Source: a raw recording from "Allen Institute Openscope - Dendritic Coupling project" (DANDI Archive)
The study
Awake, head-fixed mice, free to run on a wheel, watched Gabor-patch sequences and natural movies during two-photon imaging at two depths of a visual cortical area. The project asks whether coupling between apical dendrites and cell bodies depends on how well visual input matches predictions.

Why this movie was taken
It is one recording of many, and the excerpt was not chosen for what it shows. Female mouse 655042 (Cux2-CreERT2;Camk2a-tTA;Ai93, 98 days old), anteromedial visual area. Layer 2/3 pyramidal neurons express GCaMP6f, brighter when calcium rises with activity. Left: nominal depth 50 µm, aimed at apical dendrites (may include upper somata). Right: 150 µm, aimed at cell bodies. A bright cell can ghost at the same spot in the other panel. Blank screen 0 to 9.8 s; then regular Gabor sequences without violations to 50.3 s (four 0.3 s images, then 0.3 s blank, every 1.5 s). Mean running speed per 2.5 s was 7 to 33 cm/s. There are 160 frames, about 0.32 s apart, each averaging three raw frames, so single Gabor images are barely resolved. Authors motion-corrected and denoised the data. Contrast is fixed but set separately per panel (gamma 0.7). Scale not recorded; orientation may be rotated or mirrored.

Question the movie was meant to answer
How does calcium signal behave at each depth during blank screen and regular Gabor sequences, and is activity in the two planes related?

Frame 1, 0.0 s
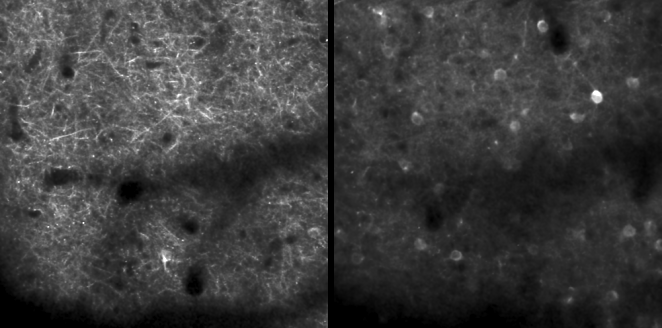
Layer 2/3 pyramidal neurons of the anteromedial visual area are being sampled at two levels: the upper plane cuts a dense mesh of fine neurites, probably mostly apical tuft dendrites, and the deeper plane cuts their cell bodies. In these neurons, basal and perisomatic inputs drive the soma, while the tuft collects long-range, feedback and neuromodulatory input. Somatic spikes can propagate back into the tuft, and strong tuft input can trigger local calcium events, so the two compartments may act together or apart. GCaMP6f reports calcium from either source. The experiment starts with a blank screen in a running mouse, then adds predictable Gabor sequences to probe that coupling.

At this moment there is no patterned stimulus, so any activity is spontaneous or linked to running. Most visible somata are dim rings, because the indicator stays out of the nucleus. One deep soma is much brighter and nearly filled, so it may be firing, though high expression or poor health could look the same in one frame. Short dendritic segments stand out in the upper plane, but they could be resting fluorescence. Blood vessels exclude the indicator as dark holes, and the broad dark band at both depths is probably the shadow of an overlying surface vessel.

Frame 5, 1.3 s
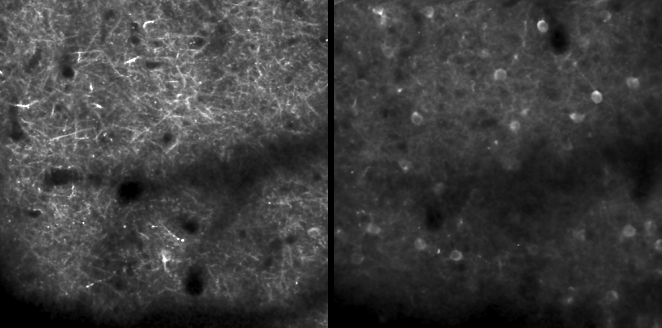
Spontaneous activity is passing between different neurons while the screen is blank. The brightest deep soma dims steadily over about a second, and its nucleus becomes distinguishable. This fits a GCaMP6f transient decaying after a burst, so high expression or poor health alone no longer explains its brightness. No comparable bright tuft fades with it in the upper plane, although its dendrites may lie outside that plane.

In the upper plane, a beaded process near a vessel starts to brighten by 0.6 s and stays lit, together with other small beads some distance away. The beads could be boutons of a labelled axon, so this signal need not be dendritic. Several separated neurite segments then brighten together at 1.3 s, while most of the mesh stays unchanged. Their shared onset suggests branches of one or a few active neurons, perhaps invaded by back-propagating spikes.

A compact spot in the deep plane flares in the same frame as those segments. It does not lie beneath any of them, so ghosting is unlikely, and it could be the apical trunk of their parent neuron cut in cross-section. Two previously faint deep somata also brighten, but they start by 0.6 to 0.9 s, before the branches, so they are poorer matches.

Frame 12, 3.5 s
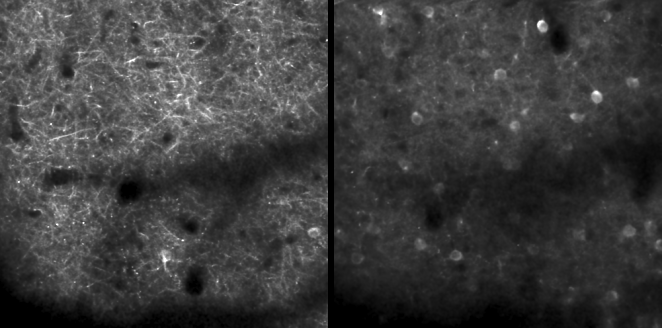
A second burst of spontaneous activity crosses the network while the screen is still blank, and this time soma and tuft branches are active together. The deep soma beside the large vessel brightens by 2.5 s, jumps to a filled, very bright profile at 2.8 s, and is already declining at 3.5 s. That fast rise and slower fall fit a spike burst, with indicator and calcium kinetics stretching the decay.

In the upper plane, the branches that lit together at 1.3 s weaken, rise again at 2.5 s, peak at 2.8 s and sink into the mesh by 3.5 s. Their repeated joint activity supports a shared source, probably one neuron's branches. The vessel-side soma keeps nearly the same time course here, but it rose only slightly during their first event. The small deep-plane spot brightens with the branches in both events, so it is the better candidate for a process of their parent, and the vessel-side soma may simply share drive with that cell.

The beaded process fades separately, so it probably belongs to another neuron.

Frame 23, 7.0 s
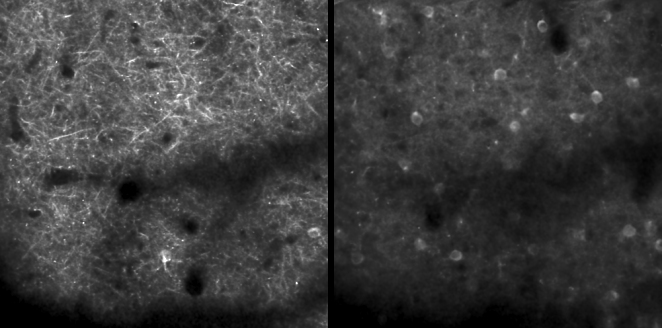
The spontaneous bursts are dying away with the screen still blank, and the deep somata are returning to rest at different rates. The soma beside the large vessel falls quickly after 3.5 s and is a dim ring by about 5 s, with its nucleus dark again, as expected for a GCaMP6f transient after firing stops. A second bright soma nearby dips at about 4.1 s, climbs modestly again to 5.1 s and only then declines. That second rise means it spiked again, since indicator decay alone could only have dimmed it.

In the upper plane, several separated segments, including one crossing a vessel, flash together at 5.1 s and mostly fade by 5.7 s. Their synchrony suggests branches of one or two neurons, perhaps invaded by back-propagating spikes or driven by tuft input. The second soma's new rise had begun slightly before this flash, so it could share drive with some of these branches, but its timing does not identify it as the parent. By 7.0 s both planes are quieter. The mouse was still running, but at its slowest of the blank period (about 7 cm/s), so reduced locomotor drive may contribute to the lull.

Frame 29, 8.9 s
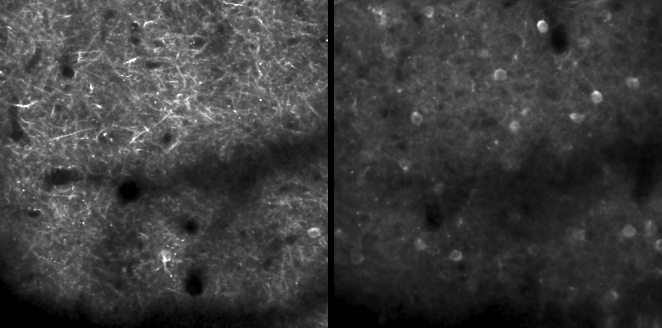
Spontaneous firing returns before any pattern appears, so the quiet at 7.0 s was a pause rather than a lasting decline. Two deep somata fire in succession: one jumps at 7.3 s and fades slowly from about 7.6 s, while the soma beside the large vessel starts rising at 7.6 s, is brightest at 7.9 to 8.2 s, then drops. The second cell's longer climb suggests spikes spread over several hundred milliseconds. Their staggered onsets fit loosely shared network drive or independent firing, and most other somata barely change.

In the upper plane, several scattered segments, including one beside a vessel, stand out together at 8.9 s, when both somata are already fading. Back-propagated spikes from their earlier bursts should have reached the tuft within milliseconds, so those bursts are unlikely to explain this flash. The small deep-plane spot that lit with these branches earlier brightens with them again, which fits an apical trunk passing through the deep plane on its way to a soma out of view. Local calcium events confined to the tuft fit less well, because the signal reaches the deeper process too.

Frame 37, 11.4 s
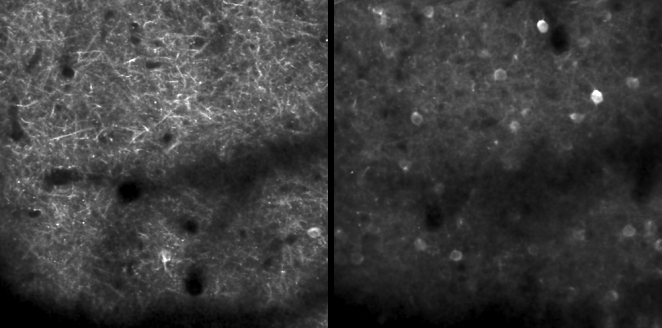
The Gabor sequences have begun, and the deep plane responds sparsely, if this is a response at all: two somata fire strongly while nearly all others stay near rest. The soma beside the large vessel settles to a dim ring by 9.8 s, jumps to a filled, very bright profile at 10.4 s, about 0.6 s after stimulus onset, peaks at 10.7 s and is dimming by 11.4 s. A second soma changes little until 11.1 s and then flares at 11.4 s, near the start of the next sequence. Each could be driven by a particular Gabor image, but the vessel-side cell burst similarly during the blank, so one event apiece cannot separate visual drive from spontaneous firing.

In the upper plane, the branches that flashed at 8.9 s light again with the vessel-side soma, rising at 10.4 s, peaking at 10.7 s and mostly returning to the mesh by 11.4 s. The small deep-plane spot follows them. The planes are therefore active together here, as at 2.8 s, but these same branches stayed quiet when this soma burst at 7.9 s. Shared drive to separate neurons explains that better than a fixed link from this soma to these branches. None of them clearly joins the second soma.

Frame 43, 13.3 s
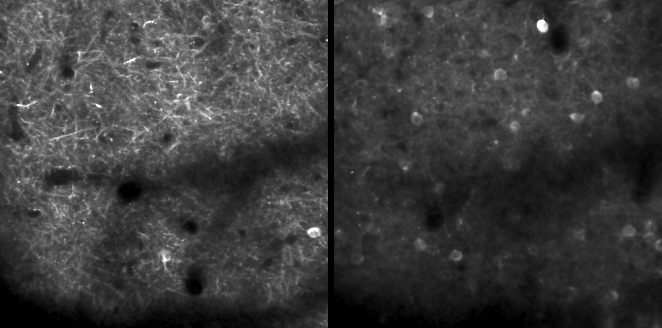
The soma beside the large vessel keeps firing in separate bursts, loosely paced like the Gabor sequences so far. Its calcium decays until 11.7 s, rises at 12.0 s to a peak at 12.3 s, dips at 13.0 s and rises again by 13.3 s. Counting its 10.4 s burst, the onsets are about 1.6 and 1.3 s apart, close to the 1.5 s cycle, and each falls near the second or third Gabor image. Three bursts are weak evidence, and the cell also burst during the blank, but visual drive is possible. The second soma decays steadily from its 11.4 s flare without answering the next sequence.

In the upper plane, a soma near the edge of the field fires at 12.3 to 12.6 s and stays bright, so this plane does include some cell bodies. Separately, a neurite beside a vessel lights at 13.0 s, and scattered segments join it by 13.3 s, as the vessel-side soma rises again. They were silent at that soma's 12.3 s peak, so only some of its bursts are matched. The small deep-plane spot brightens with these branches at 13.0 to 13.3 s and stays dim at 12.3 s, as it should if it belongs to their parent.

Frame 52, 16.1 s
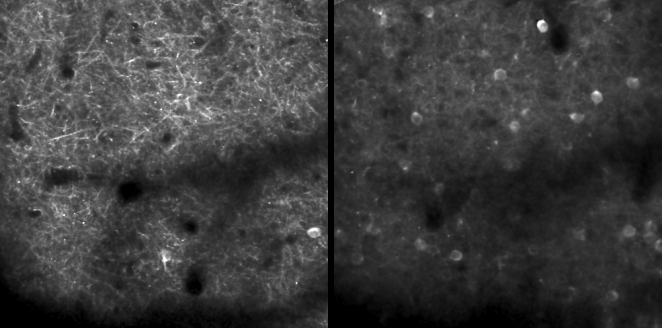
The vessel-side soma and a scattered set of upper-plane branches now rise and fall roughly together. The soma is very bright from 13.3 to 13.9 s, eases by 14.5 s, recovers by 14.9 to 15.2 s and drops by 16.1 s. The branches follow a similar course: they fade by 14.5 s, stand out again at 15.2 s and have mostly sunk into the mesh by 16.1 s. Back-propagating spikes from this cell could explain the match, but the branches' silence at its 7.9 and 12.3 s bursts argues against a fixed link. The small deep-plane spot rises with the branches at both flashes and has missed none of their strong ones, so their parent is more likely another neuron that shares drive with this soma. The soma's recovery again comes near the second or third Gabor image, the fourth sequence in a row, so that drive could be partly visual.

The upper-plane soma peaks again at 13.9 s and then dims over more than two seconds, slower than GCaMP6f decay after a brief burst usually is, so it probably kept spiking. Most other deep somata stay near rest as sequences repeat, so there is still no obvious population response to the Gabors.

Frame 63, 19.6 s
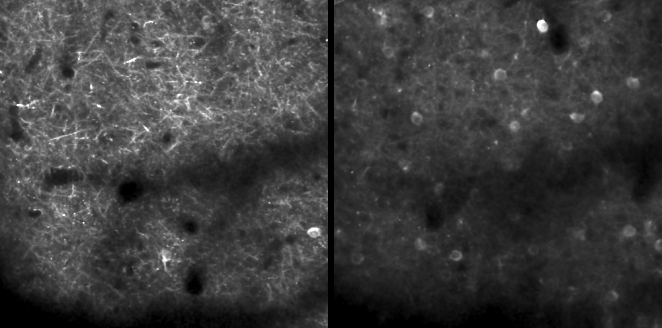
A scattered set of upper-plane dendritic branches is only weakly active for several seconds, then fires strongly together. The segments rise faintly between 16.8 and 17.7 s, return to the mesh and at 19.6 s light at once in several separated pieces, including one beside a vessel that is probably the segment from earlier flashes. Such shared onset still points to one neuron, invaded by back-propagating spikes or driven by tuft input. The small deep-plane spot brightens sharply in the same frame. It is not at the ghost position of any bright segment, so it is probably part of the same cell.

The vessel-side soma is related to the branches only loosely. It falls to 16.4 s, climbs again by 17.4 s, peaks at 18.7 s while the branches are silent, dips at 19.3 s and rises again at 19.6 to 19.9 s as they flash. Some of its spikes coincide with the branches and some do not, which fits shared drive better than parentage. A fainter deep-plane trace directly beneath the vessel-side segment is probably ghosting, not coupling.

Most other somata barely change as the sequences repeat, so any visual response remains sparse.

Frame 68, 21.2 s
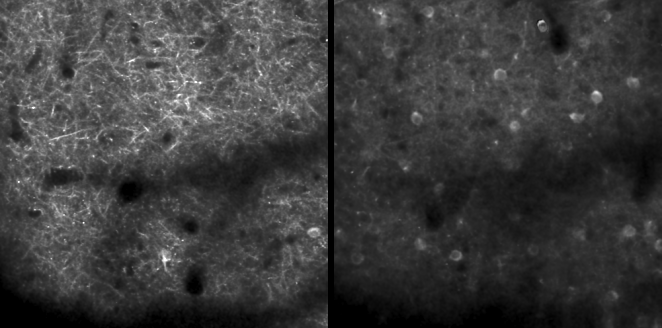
The active cells are falling back towards rest at both depths. The vessel-side soma stays very bright to 19.9 s, then dims to a ring with a dark nucleus by 21.2 s. This fits its long spiking episode ending, with GCaMP6f and calcium decay setting the fall. The branches that fired at 19.6 s weaken from 19.9 s and mostly return to the mesh by 20.2 s, as does the deep-plane spot that lit with them, so theirs was one brief event rather than sustained tuft activity.

The upper-plane soma, bright again at 19.6 s, also dims, mostly between 19.9 and 20.9 s. The three declines overlap, but this is weak evidence of coupling because indicator decay makes unrelated events end similarly. Onsets are more telling: the vessel-side soma did rise again as the branches lit, but from an already active state.

A new Gabor sequence should have begun near 20.3 s, yet no visible soma or branch clearly brightens by 21.2 s, so these active cells are not being reliably re-driven by each sequence.

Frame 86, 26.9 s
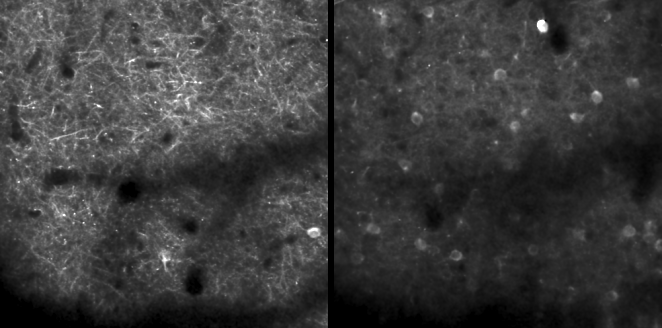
The vessel-side soma starts a new firing episode, and this time its onset nearly coincides with a tuft event. It is a dim ring at 21.2 s, already rising at 21.5 s and filled by 21.8 s, when scattered upper-plane segments also stand out before mostly fading by 22.4 s. Both start from rest, which would fit back-propagating spikes, but the small deep-plane spot brightens with the branches as before, so shared drive to two neurons remains the better explanation.

The soma declines well towards rest by 24.3 s, bursts again at 25.3 to 25.6 s and once more from 26.6 s, filling by 26.9 s. The branches stay silent through the 25.6 s burst and are only beginning a weak rise at 26.9 s, so the link is inconsistent. The upper-plane soma rises slightly around 22 s, fades and brightens clearly at 26.9 s, so the two somata overlap only loosely.

One faint deep soma becomes visible by 22.8 s and stays so, while most others remain near rest. The first episode began before the sequence due near 21.8 s and the last just after the one due near 26.3 s, so neither shows reliable drive by sequence onset.

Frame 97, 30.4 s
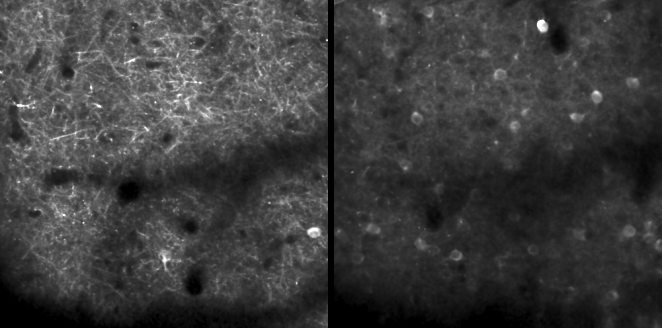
The upper-plane soma fires a strong burst, and a process beside it lights up too. The soma is bright by 27.2 s, reaches its peak at 28.1 to 28.5 s and eases from 28.8 s, but it stays well above rest beyond 30 s, so it probably keeps spiking. A short segment next to it rises and falls on nearly the same course and clears sooner. It is probably the cell's own dendrite, invaded by spikes, although no continuous connection is visible. The rise began before the sequence due near 27.8 s, so that sequence did not start it.

The vessel-side soma stays active, easing by 29.1 s and recovering from 29.7 s to a peak at 30.0 s, which implies renewed spiking. The scattered tuft branches, including the vessel-side segment, rise weakly at 27.2 s, are quiet at 29.7 s, begin at 30.0 s and flash together at 30.4 s. They lag the soma's onset by about one frame, too long for back-propagation of its first spikes, though later ones are not excluded. The deep-plane spot brightens with the branches both times, which again points to a different parent. Most other deep somata stay near rest.

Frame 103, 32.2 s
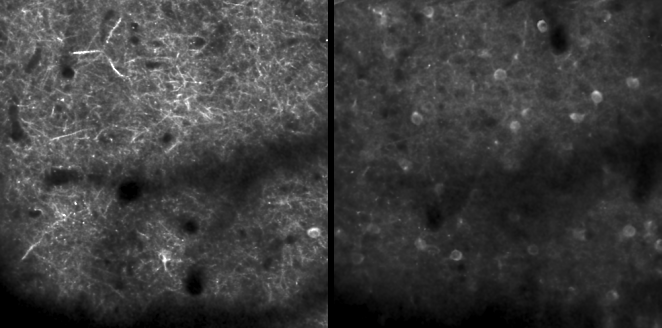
A different dendritic tree now becomes active while the earlier cells fall back towards rest. Three processes that converge in the upper plane brighten from 31.9 s and are strong by 32.2 s, although they were faint and steady before. This looks like a branching apical dendrite, with calcium rising across several arms at once. A distant oblique process, across the large vessel shadow, lights at the same time, so it may belong to the same neuron or share its drive. Back-propagating spikes, or a tuft event that spread widely, fit better than one synapse or a single isolated branch.

No visible deep soma starts with them, so the parent probably lies out of view, or its soma did not fire. The vessel-side soma is a poor candidate: it dims from about 31.0 s to a ring by 32.2 s as these branches rise. The segments that flashed at 30.4 s had largely faded by 31.0 s, so at least two separate dendritic groups are active in this tuft mesh. The onset falls late in a Gabor sequence, but one event cannot show visual drive.

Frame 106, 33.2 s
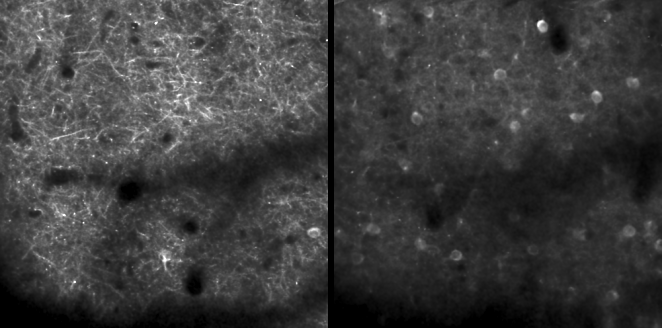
The newly active dendritic tree shuts off quickly, and the vessel-side soma then starts another burst, so the two depths are active in turn. The three converging processes drop together by 32.6 s and are faint by 32.9 s, and the distant oblique process fades with them. Their matching rise and fall strengthens the case for one neuron's branches, or at least shared drive. The fast decay indicates a brief event; thin dendrites usually clear calcium faster than somata because they have more membrane per volume.

The vessel-side soma is a ring at 32.2 s, brightens slightly by 32.6 s and reaches an intermediate level by 32.9 to 33.2 s, well below its strongest bursts. The familiar scattered branches and their deep-plane spot stay silent, unlike at 21.8 s. A different, small set of upper-plane segments brightens from 32.9 s instead. They may share drive with the soma, but they did not light with most of its earlier bursts. A sequence was due near 32.3 s, so visual drive is possible, but this cell has skipped many sequences and also burst during the blank. Most other somata stay near rest.

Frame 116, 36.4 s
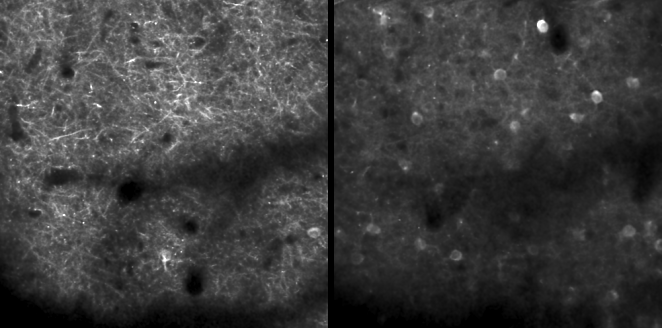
A second deep neuron fires a brief burst, while the vessel-side cell and the familiar tuft follow their own course. This soma jumps from a moderately bright ring to a filled profile at 34.1 s and has lost much of that signal by 34.8 s, as expected for a few spikes followed by GCaMP6f decay. One short upper-plane segment lights at 34.1 s, but it is brightest at 34.5 to 34.8 s, while the soma is already fading, and the same place was active near 10, 17 and 20 s without this soma. The match is therefore probably chance or shared drive rather than back-propagation. The burst came soon after the sequence due near 33.8 s, yet this cell does not repeat it after the next one. A small set of segments that had begun to brighten just before peaks at 33.5 s and fades.

The vessel-side soma falls to a ring by 34.1 s, climbs by 34.8 s and is very bright by 35.4 s with no response from the familiar branches. It then dips at 36.0 s and starts to rise again at 36.4 s, in the frame when those branches, including the vessel-side segment, flash together. The pairing is thus occasional, as before, which fits shared drive better than a fixed somatic source.

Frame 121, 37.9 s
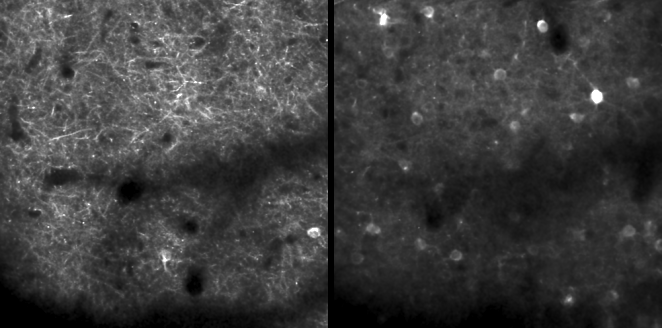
Several neurons now fire almost together in the deep plane, a rare moment of shared activity in an otherwise sparse population. One soma, a moderately bright ring through 37.6 s, fills completely at 37.9 s, and the process running from it toward the large vessel brightens near the cell body. This is probably a proximal dendrite filling with calcium as spikes invade it. A second deep soma, previously faint, flares in the same frame, and a neighbour of it brightens more modestly. A third, distant cell starts slightly earlier, by 37.6 s, as does the upper-plane soma.

Common input would explain this clustering, and the main jump falls near the fourth Gabor image of the sequence due from 36.8 s. The same cells did not all respond this way to earlier sequences, so a chance overlap or a network-state change is as likely.

The tuft branches that flashed at 36.4 s are mostly gone by 37.0 s and do not rejoin. Other upper-plane segments, quiet until now, do light with the burst at 37.9 s. They lie away from the deep soma's ghost, so they may be branches of the firing cells invaded by spikes, though one event cannot say whose. The vessel-side soma fades from 36.7 s with only a small bump at 37.6 s, apparently outside the event.

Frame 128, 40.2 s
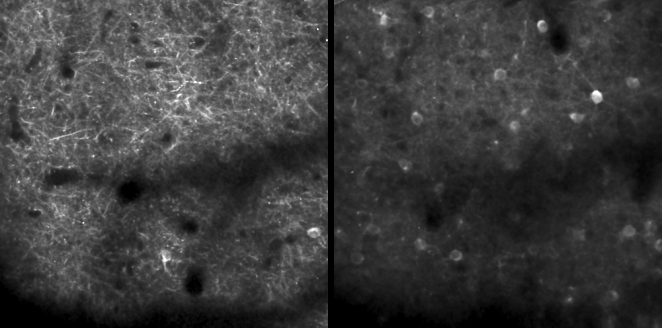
Two of the neurons that fired together at 37.9 s fire together again, which makes shared drive more likely than a chance overlap. The faint soma that had flared stays bright to 38.6 s, falls by 39.2 s and jumps again at 39.5 s. The larger filled soma eases by 38.9 s, climbs again from 39.2 s and peaks at 39.5 s before both drop by 40.2 s. Its second rise means renewed spiking, although part of its course is hidden at the display limit.

The two peaks are about 1.6 s apart, and both fall near the expected fourth Gabor image, so this is the best hint of sequence-linked firing so far. Two cycles remain weak evidence, and the distant third cell repeats only weakly, at 39.8 s.

In the upper plane, a rounded profile almost exactly above the filled soma follows it, so it is probably ghosting. Several thin segments well away from that spot also peak at 38.3 s and fade by 38.6 s, and a few rise weakly again at 39.5 s. These are not ghosts, so tuft branches do take part, most strongly in the first burst. The familiar scattered branches stay silent, and the vessel-side soma settles towards a ring by 39.2 s, so both are apparently outside this group.

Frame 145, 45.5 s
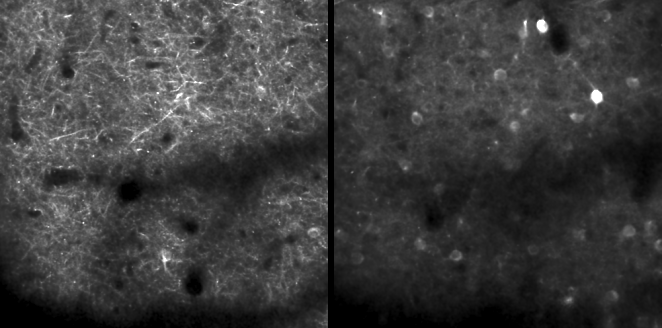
The larger filled deep neuron is now firing close to the sequence rhythm, and a few upper-plane branches fire with it. It bursts at 40.8 to 41.1 s, more weakly at 43.9 to 44.3 s, and strongly again at 45.5 s. Since 37.9 s its bursts have fallen near the fourth Gabor image in all but one sequence, the one due from 42.3 s. At 41.1 s no partner clearly repeats, yet three separated upper-plane pieces that lit at 38 s light again with it, and once more at 45.5 s. That repeated match, away from the ghost, makes them good candidates for its own tuft, reached by spikes only in its strongest bursts. The distant third cell rejoins at 45.5 s.

The vessel-side soma brightens at 42.7 s, when the familiar scattered branches also flash, and saturates at 45.5 s. A thin process near it starts at 42.4 s, before this soma, outlasts it and ignored all its earlier strong bursts. A faint rounded profile brightens beside the process, so it probably belongs to a different, slightly out-of-focus cell.

A long oblique branch also lights strongly at 45.5 s. It was silent at 41.1 s and part of it has been active at other times, so its parent is unclear and shared drive is plausible.

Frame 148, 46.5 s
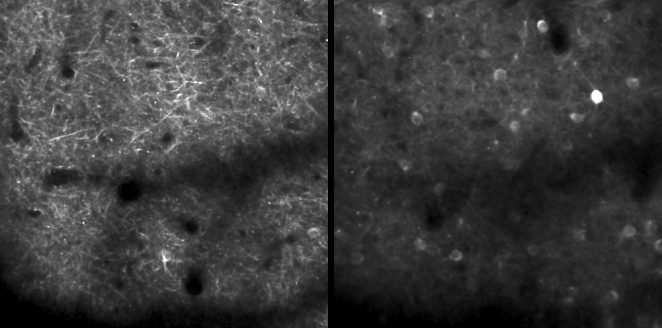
The 45.5 s burst is ending, and the deep neurons that fired in it return towards rest at different rates. The vessel-side soma is still filled at 45.8 s, then falls to a much dimmer profile by 46.5 s. The thin process near it fades over the same time, but since it has been active without this soma before, their shared decline does not make it this cell's dendrite. The larger filled soma stays near saturation, but the process running toward the vessel weakens and the ghost above it fades, so its calcium is probably already falling behind the display limit. The distant third cell declines with it.

The few upper-plane pieces that have repeatedly lit with the larger soma stay bright to 45.8 s and are nearly dark by 46.5 s, as expected if thin branches of this neuron clear calcium faster than its soma. The oblique branch likewise stays bright to 45.8 s and drops by 46.2 s. Its course resembles several cells, so its decay cannot identify its parent.

A sequence was due near 45.8 s, yet no visible soma clearly brightens to its first images, again arguing against a strong population response.

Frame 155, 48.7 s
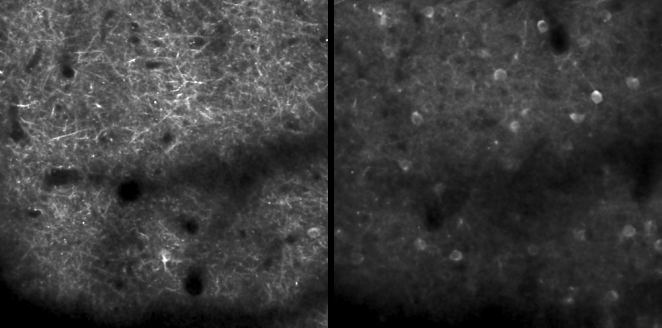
The larger filled deep neuron probably fires again before its calcium runs down. It dims just enough at 46.8 s to show internal texture, saturates again at 47.1 s, then falls to a modest profile by 48.1 s. Its unsaturated ghost also rebounds slightly and the distant third cell brightens with it, so the event is real. It falls near the expected end of the fourth Gabor image, about 1.6 s after the 45.5 s burst, making six such bursts in the seven sequences begun from 36.8 to 45.8 s. The following sequence brings no comparable burst by 48.7 s, so any visual drive is temporary or unreliable.

The vessel-side soma keeps dimming to a ring. The familiar scattered tuft branches, including the vessel-side segment, begin at 48.4 s and flash together at 48.7 s, and the small deep-plane spot brightens with them. That soma is near rest, so display saturation cannot hide a strong burst there. This is clear evidence against it as their parent through back-propagation. A parent whose apical trunk crosses the deep plane at that spot, with its soma out of view, fits better than local events confined to the tuft.

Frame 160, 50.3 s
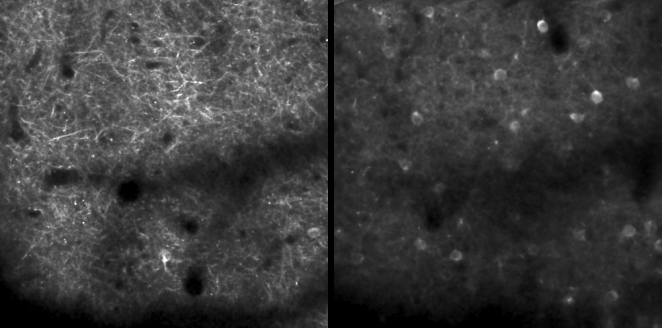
The vessel-side soma fires a new burst just after the tuft event, so this time the tuft leads. The soma is a dim ring at 48.7 s, brightens by 49.0 s, fills by 49.3 to 49.6 s and has dimmed clearly by 50.3 s, while the scattered tuft branches and their deep-plane spot are back to baseline by 49.0 to 49.3 s. The branches fade as somatic calcium climbs, which argues against this burst driving them. If another neuron owns the branches, the order reflects two cells sharing drive or firing by coincidence, rather than tuft input triggering this soma's spikes.

The burst begins early in the sequence due near 48.8 s, but many sequences evoked none at that point. The larger filled soma rises only slightly. Across the excerpt, firing is sparse in blank and Gabor periods alike. The vessel-side soma and the tuft group coincide often but not reliably, whereas the tuft group and the small deep-plane spot rise together in nearly every event. The two planes are therefore related through particular neurons rather than as whole populations.

